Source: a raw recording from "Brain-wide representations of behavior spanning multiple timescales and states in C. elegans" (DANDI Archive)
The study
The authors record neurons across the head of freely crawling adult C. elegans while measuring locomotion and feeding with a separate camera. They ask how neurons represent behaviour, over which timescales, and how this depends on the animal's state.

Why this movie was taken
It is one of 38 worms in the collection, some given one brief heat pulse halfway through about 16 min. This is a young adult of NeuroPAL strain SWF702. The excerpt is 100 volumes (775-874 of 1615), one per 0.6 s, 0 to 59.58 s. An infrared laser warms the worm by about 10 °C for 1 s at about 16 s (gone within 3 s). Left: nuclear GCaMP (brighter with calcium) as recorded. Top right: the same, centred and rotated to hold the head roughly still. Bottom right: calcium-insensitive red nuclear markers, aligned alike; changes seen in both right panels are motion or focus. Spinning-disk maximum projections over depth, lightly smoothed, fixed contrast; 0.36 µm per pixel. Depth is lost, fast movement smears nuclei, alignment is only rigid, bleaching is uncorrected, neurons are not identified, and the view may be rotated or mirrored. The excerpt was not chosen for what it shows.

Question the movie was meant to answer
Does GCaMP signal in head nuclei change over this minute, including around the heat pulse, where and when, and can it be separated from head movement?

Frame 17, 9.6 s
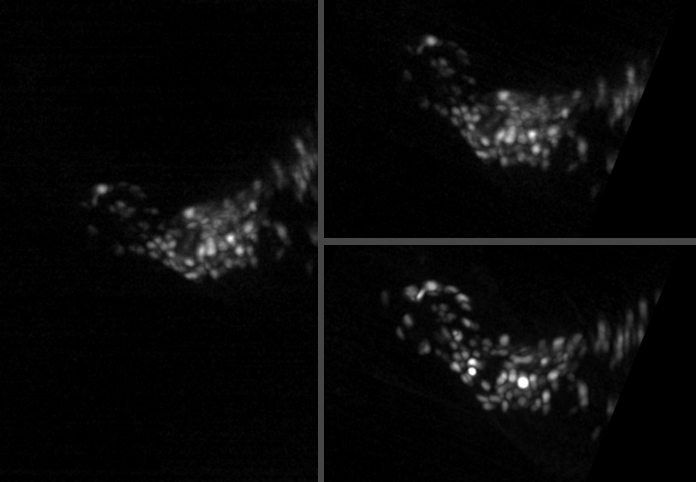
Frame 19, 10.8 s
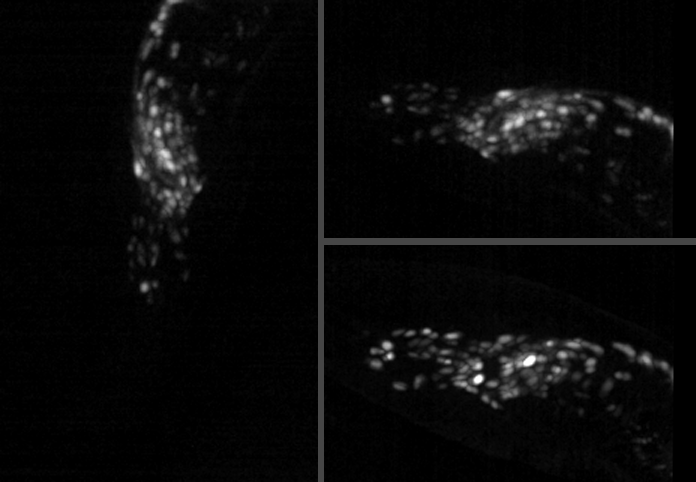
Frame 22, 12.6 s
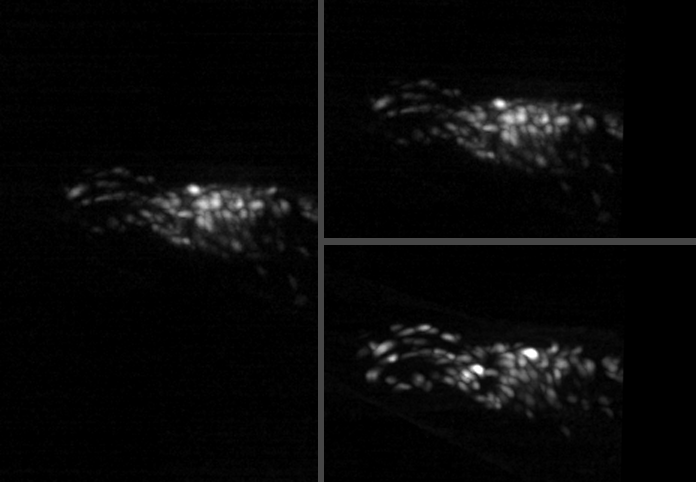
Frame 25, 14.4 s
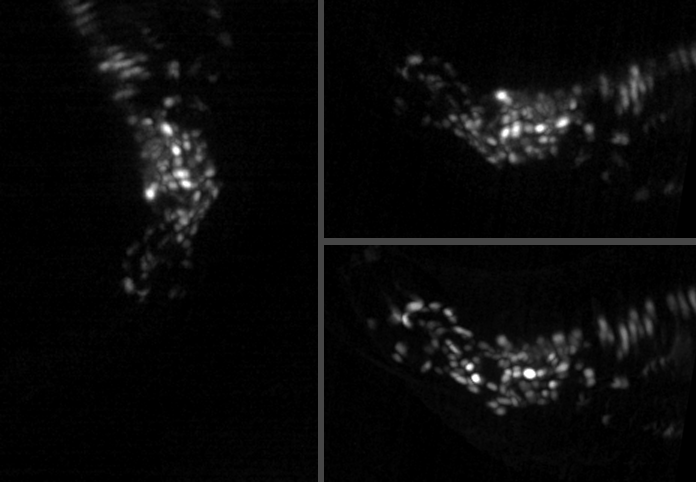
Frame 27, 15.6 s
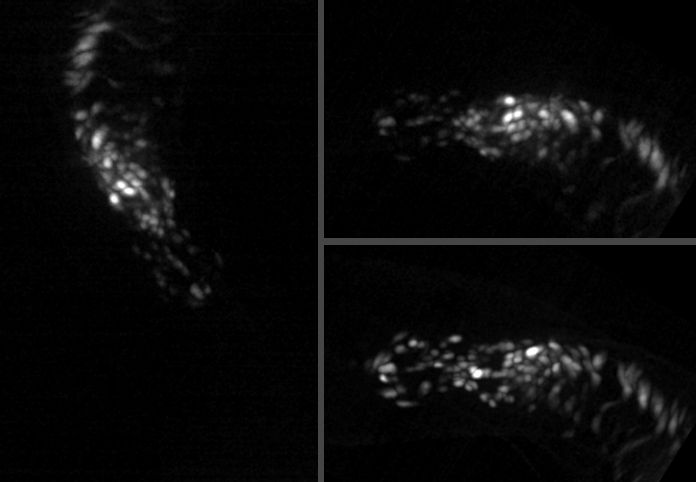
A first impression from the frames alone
Two backing-linked groups appear to switch in sequence, with the row lagging the front neuron both on and off. The front cord-side neuron is already brightening in GCaMP at 9.6-10.8 s, while the row becomes clear only at about 13.8-14.4 s. In the third reversal the front neuron rises at 49.3-50.6 s and the row strengthens by 51.8 s. After the second reversal ends (37.3 s) the front neuron fades first, while the row is still bright at 39-41 s. A matching order at onset and offset would suggest a chain or slow integrator rather than one shared reversal command. Roll exposing the row and differences in reporter kinetics are alternatives, and the first reversal's offset is less clearly ordered.

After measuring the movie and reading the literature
No consistent front-to-row order in reversal neurons
In this worm a front neuron and the row of nuclei behind it all brighten during each of three backward crawls, but the whole row followed the front neuron at only one of three starts and was not shown to follow it at either of two ends, so a front-to-row chain is not supported, although one rear nucleus does tend to start late.

Not run, and needed for any claim of a chain: 3D tracking, deconvolution, cell identity and the full recording. What follows is 2D timing from one minute of one worm, with a partial look at a second.

The first reader proposed that a front neuron switches first and a row behind it follows, at both the start and end of backward crawling. I followed the front nucleus (V) and three row nuclei (A, C, D), dividing green by the red marker. The reversal-linked brightening is seen in 3 of 3 reversals and begins before the heat pulse.

The full order, with all three row nuclei after V, held at 1 of 3 onsets and 0 of 2 offsets. At onset 1, V, A and D climb together from 9 to 14 s and C is already two-thirds up at 9.6 s. Row nuclei are separable at 9.6-10.8 s, before the row becomes striking at 13.8-14.4 s during a sharp bend. At onset 2, A, C and D fit later than V by 0.6, 1.9 and 0.9 s, which favours the first reader, though C precedes V by threshold crossing. At onset 3, A is level or ahead (-0.4 s) and D is late (+0.7 s). Of six fitted offsets none is resolved as later, one is earlier and five are unresolved. After reversal 2, A fades late in raw green but not in the ratio, and another nucleus between C and D helps the row look persistent. Cross-correlation lags are -0.4 s for A and -0.2 s for D.

The result most against my reading is D: nominally late at 3 of 3 onsets, by 0.7-0.9 s at half rise. That is about one volume, the intervals are too narrow because they ignore autocorrelation, V clips in 39 frames, and D's red falls in reversals. Projection and clipping could therefore have produced it. I give a true calcium delay 0.2.

In a second worm the row was ahead at the two onsets read, but cells were matched by position and no D equivalent was traced. Four more movies were viewed and not timed.

The simplest reading, inferred rather than shown, is membership of the known reversal population (AVA, AVE, AIB, RIM), with variable offsets. The source paper could not be read; its record says labelled traces exist, which would settle the lags.

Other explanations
(1) Chain or slow integrator, whole row following V on and off. For: onset 2; D at onsets. Against: A and C at onset 3, C at onset 1, no resolved late offset, opposite order in rec_16049370. About 0.1.
(2) Rear nucleus D alone starts late. For: nominally 3 of 3 onsets, by 0.7-0.9 s at half rise; raw green also late at onsets 2 and 3 (32.6 v 31.3, 52.0 v 51.6 s). Against: 0.1 s difference at the 25% and 75% levels of onset 1; cross-correlation -0.2 s. As a real timing difference of any cause about 0.35, as a calcium delay about 0.2; this can coexist with the best explanation.
(3) Projection, clipping or posture makes the apparent order. Clipping of V pulls its half-rise earlier; V lies on a dark edge while the row lies among bright neighbours; sharp bends separate or smear the row. It probably contributes and could account for D's delay. It does not readily explain the brightening itself, since G/R rises in 3 of 3 reversals.
(4) The heat pulse starts the sequence. Against: V and the row are already rising at 9-14 s, before the pulse at about 16 s, and do so again in reversals 2 and 3. Below 0.05.

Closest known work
Nearest opened: PMC11326294 (passages; Kramer et al. 2024 bioRxiv, same laboratory). Same: whole-brain calcium in C. elegans, AVA, AVE, AIB and RIM as reverse-active, RIM activating together with other reversal neurons at reversal initiation. Differs: identified cells, many animals, ordered sequences linked to turns; the passages read report no front-to-row relay. What is left as new here: at most the late start of one unidentified rear nucleus in one worm.
PMC8570696 (passages opened): AIB, AVA and RIM active in reversals; RIM gap junctions with AIB, AVA, AVE. No lag measurement in the passages read.
PMC12768384 (passages opened): model with a reversal cluster AVA, RIM, AVE, AIB fitted to whole-brain data. No comparable timing in the passages read.
Abstracts only, not opened: PMC13246447 (journal version of the first); PMC8439659 (different neurons contribute to different instances of a motif); PMC6624016 (predicts motor commands and single-neuron activation).

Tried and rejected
Optical flow chained from frame 80 folded over the ganglion in early frames. A point-set fit without anchors barely moved. An anchored affine plus point-set fit worked from about frame 30 but misplaced C and D in frames 20-24, so onset 1 was placed by hand and its automatic half times in a check were not used. C jumps to neighbours and its fitted and threshold timings disagree, so its lags are weak evidence in either direction. Offset fits are wide or at window edges. My first report said D's delay was absent at the first onset; interpolating a check shows it nominally present, and I have corrected that.

